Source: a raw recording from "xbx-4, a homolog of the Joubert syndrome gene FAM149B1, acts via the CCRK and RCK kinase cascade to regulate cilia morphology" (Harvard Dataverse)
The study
The authors study XBX-4, the worm homolog of the Joubert syndrome protein FAM149B1, in sensory cilia of live wild-type worms and dyf-18 mutants. DYF-18 is the worm CCRK kinase. The deposit holds time-lapses of amphid, phasmid and AWA cilia, with kymographs and particle velocities.

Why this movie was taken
It is one of many recordings made to look for particle movement of tagged XBX-4. All were deposited, including ones filed as not moving or discarded, so movement should not be assumed. This one shows the tail of a dyf-18 mutant, imaged at the phasmid cilia. Grey is XBX-4::GFP (488 nm), expressed from the xbx-4 promoter (promoter and tag order inferred from the file name); dendrites and tissue autofluorescence may also appear. Single panel, single plane, 512 x 512 px, 0.133 µm per pixel; 419 frames, 0.301 s apart, 0 to 125.7 s. No stimulus is recorded; age, immobilisation and orientation are unknown. Lightly smoothed, fixed contrast, gamma 0.5, bright spots may clip, no bleach correction. Empty borders suggest motion alignment by the authors, so shifting black edges and whole-image jumps or rotations can be artefacts.

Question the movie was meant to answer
Where is XBX-4::GFP in dyf-18 mutant phasmid cilia, and does any of it move along them, in which direction and how fast?

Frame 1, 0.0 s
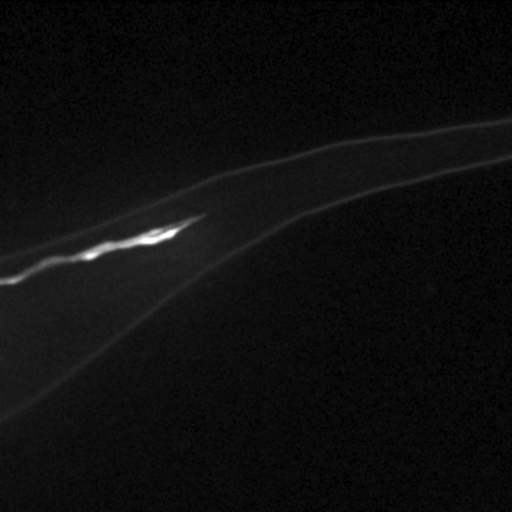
This is the tail of a living worm, where on each side the sensory neurons PHA and PHB send dendrites backward to cilia enclosed by sheath and socket glia that open to the outside through the phasmid pore. Intraflagellar transport (IFT) normally builds these cilia: kinesin-II and OSM-3 carry cargo toward the tip and dynein returns it, at roughly 0.5 to 1.3 µm/s in other studies. DYF-18, the CCRK kinase, is known to act with the MAK-like kinase DYF-5 to control cilium length and motor behaviour. This animal lacks normal DYF-18 function, so the movie asks where XBX-4 goes without it, and whether any travels like IFT cargo; at that speed a particle would shift about 1 to 3 pixels per frame.

At the start, XBX-4::GFP fills a continuous neuronal process that tapers toward the tail tip, whose cuticle shows only faintly. The protein is richest in the last 10 µm or so, where two strands lie side by side, probably the PHA and PHB cilia, and fades in the pointed end. A second enrichment about 8 µm further forward could be a ciliary base or a dendritic swelling; without a base marker, the dendrite-cilium boundary is uncertain. One frame cannot show transport.

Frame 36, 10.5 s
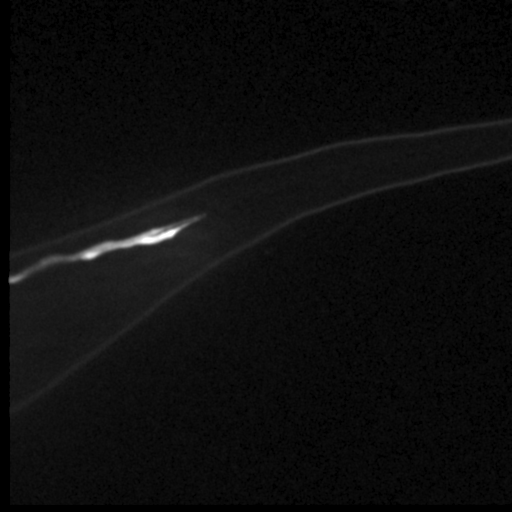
XBX-4::GFP begins to show transport within these 10 s. From about 3 s a faint spot, roughly 10% brighter than the ending around it, leaves the rear of the paired strands and creeps along the pointed end toward its tip at about 0.24 µm/s, covering nearly 2 µm by now. It follows the axis of the point and holds together, which fits a motor-driven particle better than diffusion. The speed is low: other work on phasmid cilia finds anterograde IFT at about 0.5 µm/s near the transition zone, rising above 1 µm/s further out [PMC9300729].

Most of the XBX-4 nevertheless behaves as a steady pool. The paired strands, the enrichment about 8 µm further forward and the dimmer stretch between them keep their shapes. The pool could be anchored at membrane or axoneme, or its molecules could be exchanging by diffusion; the images cannot separate these. The shortened forward end of the process is the alignment border cutting into view, not retraction, but the process there has already lost about a quarter of its signal while the strands, partly clipped, have barely changed.

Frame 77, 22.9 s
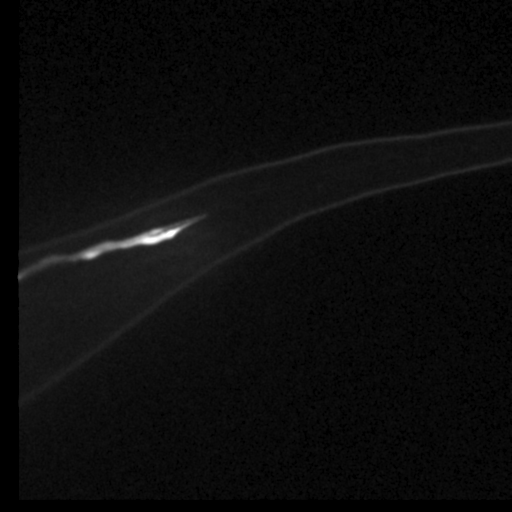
The XBX-4 particle in the pointed end of the phasmid ending finishes its visible run at about 12 s, roughly 3 µm from where it was first distinct, and fades near the tip. It could have been unloaded there, bleached or left the focal plane. No other clear particle follows before 23 s, so such events are sparse, and nothing is seen returning toward the base.

The bulk pool keeps its layout, but its brightness diverges along the process: the forward enrichment loses about 30% in these 12 s and the process leading to it about a third, while the paired strands lose only a few per cent. Bleaching alone should dim these parts more evenly, and the process also broadens slightly, so the forward part is probably sinking out of focus. Export toward the tip is unlikely, because the strands show no matching gain, although clipping there could mask a little.

A lasting step from broad strands to a thin, dim point suggests that XBX-4 is retained proximally or has less room further out. If these strands are cilia, the point could be their narrower distal segments, where doublet microtubules give way to singlets in wild-type phasmid cilia, but this is a guess.

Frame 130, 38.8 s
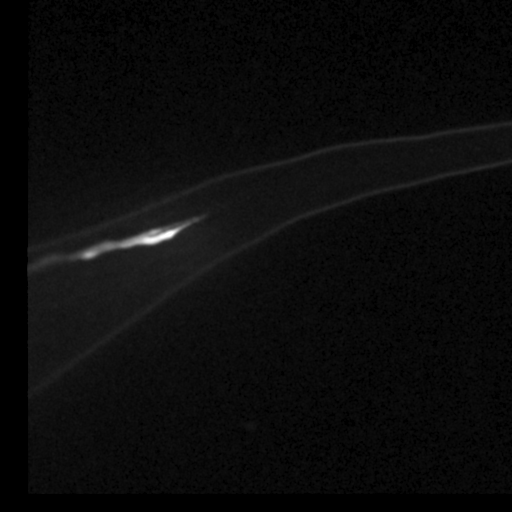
A second XBX-4::GFP particle moves along the phasmid ending, the clearest yet. It leaves the rear of the paired strands at about 26 s and travels steadily along the point to about 39 s, covering 2.6 µm toward the tip at 0.22 µm/s while standing about 12% above the surrounding signal. Its even pace and single direction point to motor transport on the axoneme, although no motor is labelled here. Kinesin-II alone crosses the crowded transition zone at about 0.1 to 0.35 µm/s in other phasmid work [PMC11043347], so a slow or hindered train is one possibility. Normal DYF-18 function is evidently not needed for XBX-4 to be carried tipward.

The particle holds little of the protein. The paired strands and the forward enrichment keep their spacing, and no deposit grows at the tip. A small soluble protein would probably even out its concentration across 8 µm within seconds to tens of seconds, so the lasting unevenness suggests binding, or simply thicker compartments. The forward enrichment has now lost more than half its starting signal, against less than a fifth in the strands, which favours defocus plus bleaching over export. The shifting border means the tail drifted a little over 1 µm before alignment.

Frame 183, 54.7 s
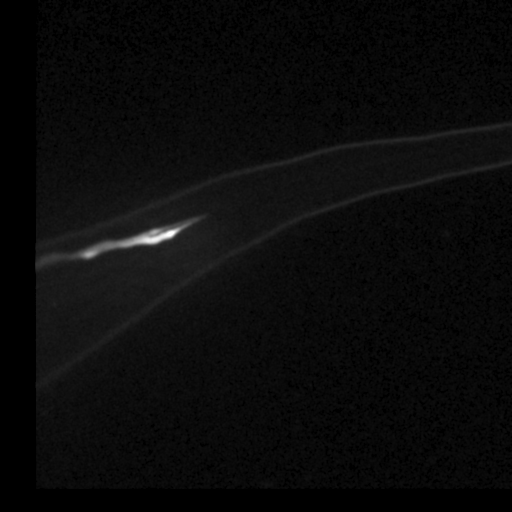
A third, fainter XBX-4::GFP particle moves tipward along the pointed end from about 38 to 48 s, at roughly 0.17 µm/s over 1.6 µm. The direction matches the earlier runs, and no spot of similar strength returns. Retrograde carriers could still exist if each holds too little XBX-4 to stand out, and molecules reaching the tip could also diffuse back. Net transport leaves the large pool unchanged in shape, so the moving fraction is small or its return balances it.

The forward enrichment brightens abruptly by about 30% at 47 s and ends this interval about as bright as it began. Bleaching cannot reverse, and a motor-driven delivery would not arrive across the whole forward stretch within one or two frames, so this is a focus step. It shows that much of the earlier loss there was defocus rather than departure of XBX-4.

The narrow gap between the two distal strands persists, which fits two neighbouring cilia or ciliary bases, each enclosed by its own membrane, better than a transient cluster of cargo. They merge into one tapered point, perhaps because PHA and PHB run too close together in the glial channel to resolve, or because one ends earlier.

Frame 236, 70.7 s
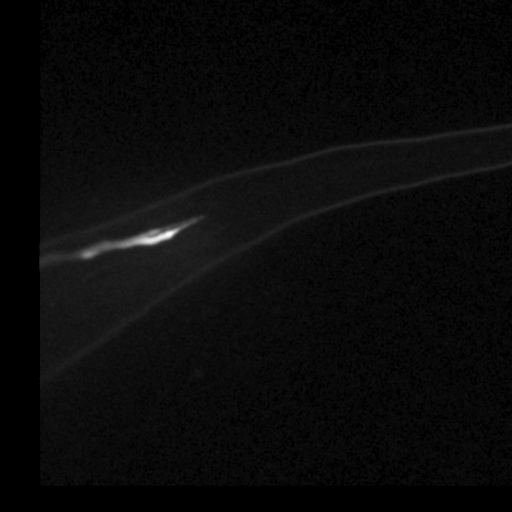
XBX-4::GFP transport in the phasmid ending is sparse in this interval. One weak spot appears at the start of the point at about 66 s and moves tipward for about 1 µm at roughly 0.22 µm/s. It is too short and faint to be as sure as the earlier runs, but it has the same direction and pace. No retrograde spot stands out, and no material collects in the point.

The bulk pool keeps its layout: the two distal strands, the gap between them and the enrichment further forward hold their positions along the ending. The strands are now clearly dimming, to about 70% of their starting signal or less, and the forward enrichment to about a quarter. The very end of the point looks slightly fainter, making it appear about 0.3 µm shorter. Because the whole point has dimmed, bleaching or a focus change explains this better than ciliary shortening.

Gradual dimming does not show that XBX-4 is immobile. Molecules could be swapping along the ending while the whole illuminated pool bleaches, and replacement from the distant cell body through a thin dendrite would probably take minutes.

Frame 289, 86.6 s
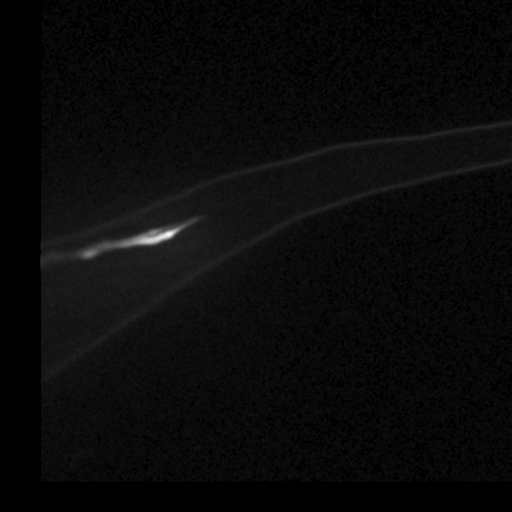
XBX-4::GFP still holds its distribution in the phasmid endings at 87 s: the paired strands, the gap between them and the enrichment further forward keep their spacing along the ending, and no particle run is clear in the point during these 16 s. Carriers bearing as much XBX-4 as the earlier ones seem to be intermittent, though dimming also makes weak ones harder to see.

Every region loses signal: the forward enrichment falls to about a fifth of its starting value, the strands to about 60% and the point to about half. The two cuticle edges flanking the endings have drawn about 1 µm closer together since the start, nearly all of it before this interval, and the forward process has shifted sideways by about 0.4 µm. The tail has therefore probably tilted or rolled, carrying its forward part out of the focal plane, with bleaching on top.

If the distal strands are cilia, XBX-4 can enter and remain in them without normal DYF-18. Whether the kinase changes how much enters, how far it reaches or how fast it moves would need a wild-type comparison.

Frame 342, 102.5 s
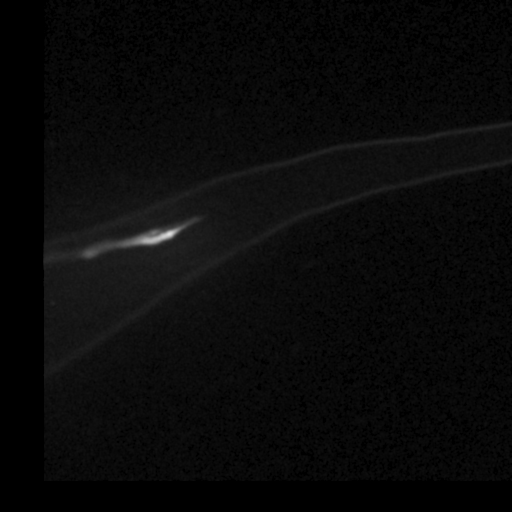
XBX-4::GFP keeps its arrangement in the phasmid endings through 102 s, with the paired strands, the gap between them and the thin point unchanged in position. No particle run is clear in the point during these 16 s.

The forward enrichment and the process leading to it become dimmer and blurrier, while the distal strands stay crisp but still lose about a fifth of their signal, and the point about as much. The blur forward and its absence in the strands mark defocus of the forward part; the loss from the sharp strands is more likely bleaching, since neither neighbouring region gains. The forward loss is therefore poor evidence that XBX-4 is leaving that site, and the strands' dimming is poor evidence of emptying.

The unchanged outlines are more informative: XBX-4 is retained in the strands, or its entry and exit balance. The sparse tipward runs seen earlier carry too little protein to reshape this pool over tens of seconds.

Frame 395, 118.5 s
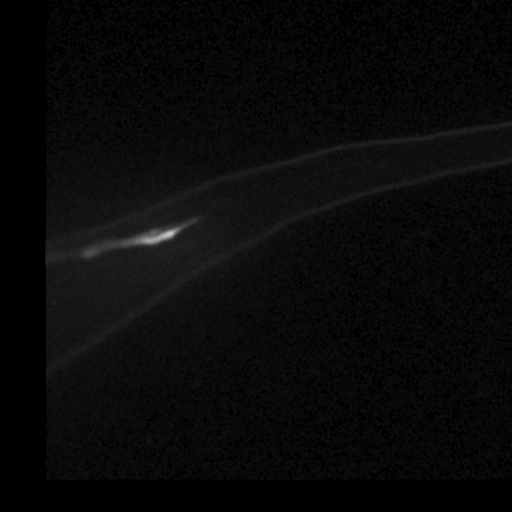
Another XBX-4::GFP particle moves along the phasmid ending. A distinct spot, nearly 9% above its surroundings, leaves the rear of the strands at about 103 s and advances 1.7 µm along the point by about 116 s, at 0.14 µm/s. It is the slowest of the runs seen, but again goes toward the tip. Slow tipward transport of XBX-4 therefore continues late in the recording, so the quiet half-minute before it was a pause between carriers, not the end of transport.

The bulk pool shows no net shift. The paired strands, the forward enrichment and the dim stretch between them keep their positions, and the point gains no lasting XBX-4. The strands fall to less than 40% of their starting signal, alongside further loss in the forward enrichment and the point. Loss from all these regions without a matching gain fits bleaching, with defocus forward, better than transfer between them or shortening of the cilia.

Over nearly two minutes the mutant endings maintain an uneven XBX-4 distribution, through retention, balanced exchange or differences in compartment volume. The movie shows that this mutant pattern is stable; without wild type it may itself be abnormal.

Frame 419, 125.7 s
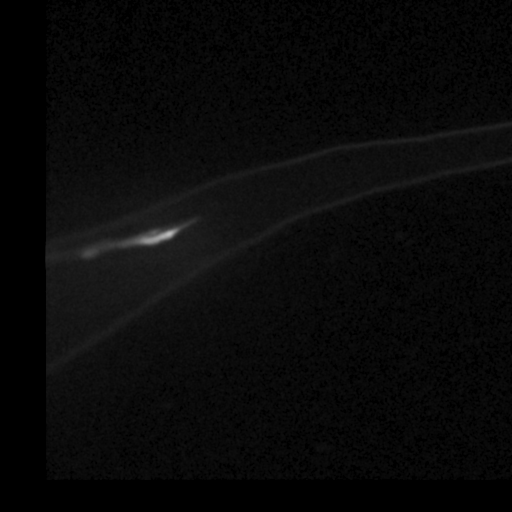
XBX-4::GFP ends the recording in the same parts of the phasmid endings. Over the last 7 s the paired strands, the forward enrichment and the thin point hold their positions and dim a little further, and no new particle can be followed. At the slow tipward pace seen earlier, a carrier would cover only 1 to 2 µm in this time, and the dim point now makes faint ones hard to detect.

The forward enrichment lies roughly 16 µm from the tip. If it marks the ciliary base, these cilia would be more than twice the roughly 7 µm usual for C. elegans cilia [PMC9300729], and loss of DYF-18 is known to elongate cilia [PMC9391949]. A dendritic swelling is more likely, because a fainter swelling lies even further from the tip, about 18 µm, in a wild-type animal of the same study. The bases may instead lie within the paired strands, whose forward edge is about 9 µm from the tip; that would make these cilia near normal or modestly long.

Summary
Phasmid neurons PHA and PHB send dendrites toward the tail tip, ending in glia-wrapped cilia that IFT motors normally build and supply. In this dyf-18 mutant, which lacks normal CCRK kinase function, XBX-4::GFP fills a continuous neuronal process. It is richest in two closely spaced distal strands, probably the PHA and PHB cilia or their bases, enriched again about 8 µm further forward, and weak in the pointed end. This layout persists from 0 to 125.7 s. On top of the steady pool, faint XBX-4 particles, about 5 to 12% above their surroundings, leave the rear of the strands and creep along the point toward the tip: clearly at 3–12, 26–39 and 103–116 s, and more weakly at 38–48 and 66–71 s. The pool dims strongly: the strands to about a third and the forward enrichment to about a tenth of their starting signal. The forward part blurs, shifts sideways and briefly rebrightens at 47 s, so tilt out of focus adds to bleaching there. The faint point looks up to 1 µm shorter by the end, mostly because it dims. The tail drifted several micrometres before alignment.

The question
Answered in part. XBX-4::GFP lies in the distal phasmid endings, very probably including the cilia, and in the process leading to them; without a base or axoneme marker, its exact ciliary position is uncertain. Most of it does not visibly redistribute, but a small fraction moves: four or five particles in two minutes, all toward the tip, at 0.14 to 0.24 µm/s over 1 to 3 µm. I found no retrograde particle in the point, although one carrying as much XBX-4 as the brightest tipward ones would have been detectable there; weaker carriers cannot be excluded. No convincing particle was found in the bright strands or further forward, where the pool, early clipping and defocus could hide it. A second dyf-18 animal shows the same tipward movement, more frequent and faster, at about 0.4 to 0.5 µm/s. The two wild-type recordings I checked gave no clear tracks, so the effect of losing DYF-18 on speed or frequency remains open.

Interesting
1. XBX-4 particles move tipward at 0.14 to 0.24 µm/s, below the 0.5 to over 1 µm/s reported for anterograde IFT in phasmid cilia [PMC9300729] but within the roughly 0.1 to 0.35 µm/s of kinesin-II crossing the transition zone [PMC11043347]. Confidence in the movement is high, in its cause low: trains could be slowed by loss of DYF-18, or by this animal's condition. Imaging XBX-4 with a tagged IFT protein and both kinesins, in wild type and mutant, would decide.

2. The visible particles go one way. XBX-4 could be released at the tip and diffuse back, or return in carriers too dim to see. Photobleaching the point and following single molecules would separate these.

3. The forward enrichment lies about 16 µm from the tip. It is more probably a dendritic swelling than the base of an elongated cilium, because a wild-type animal has one about 18 µm from its tip. Confidence is moderate. A transition-zone marker such as MKS-5 would locate the base and so show whether these cilia are long.

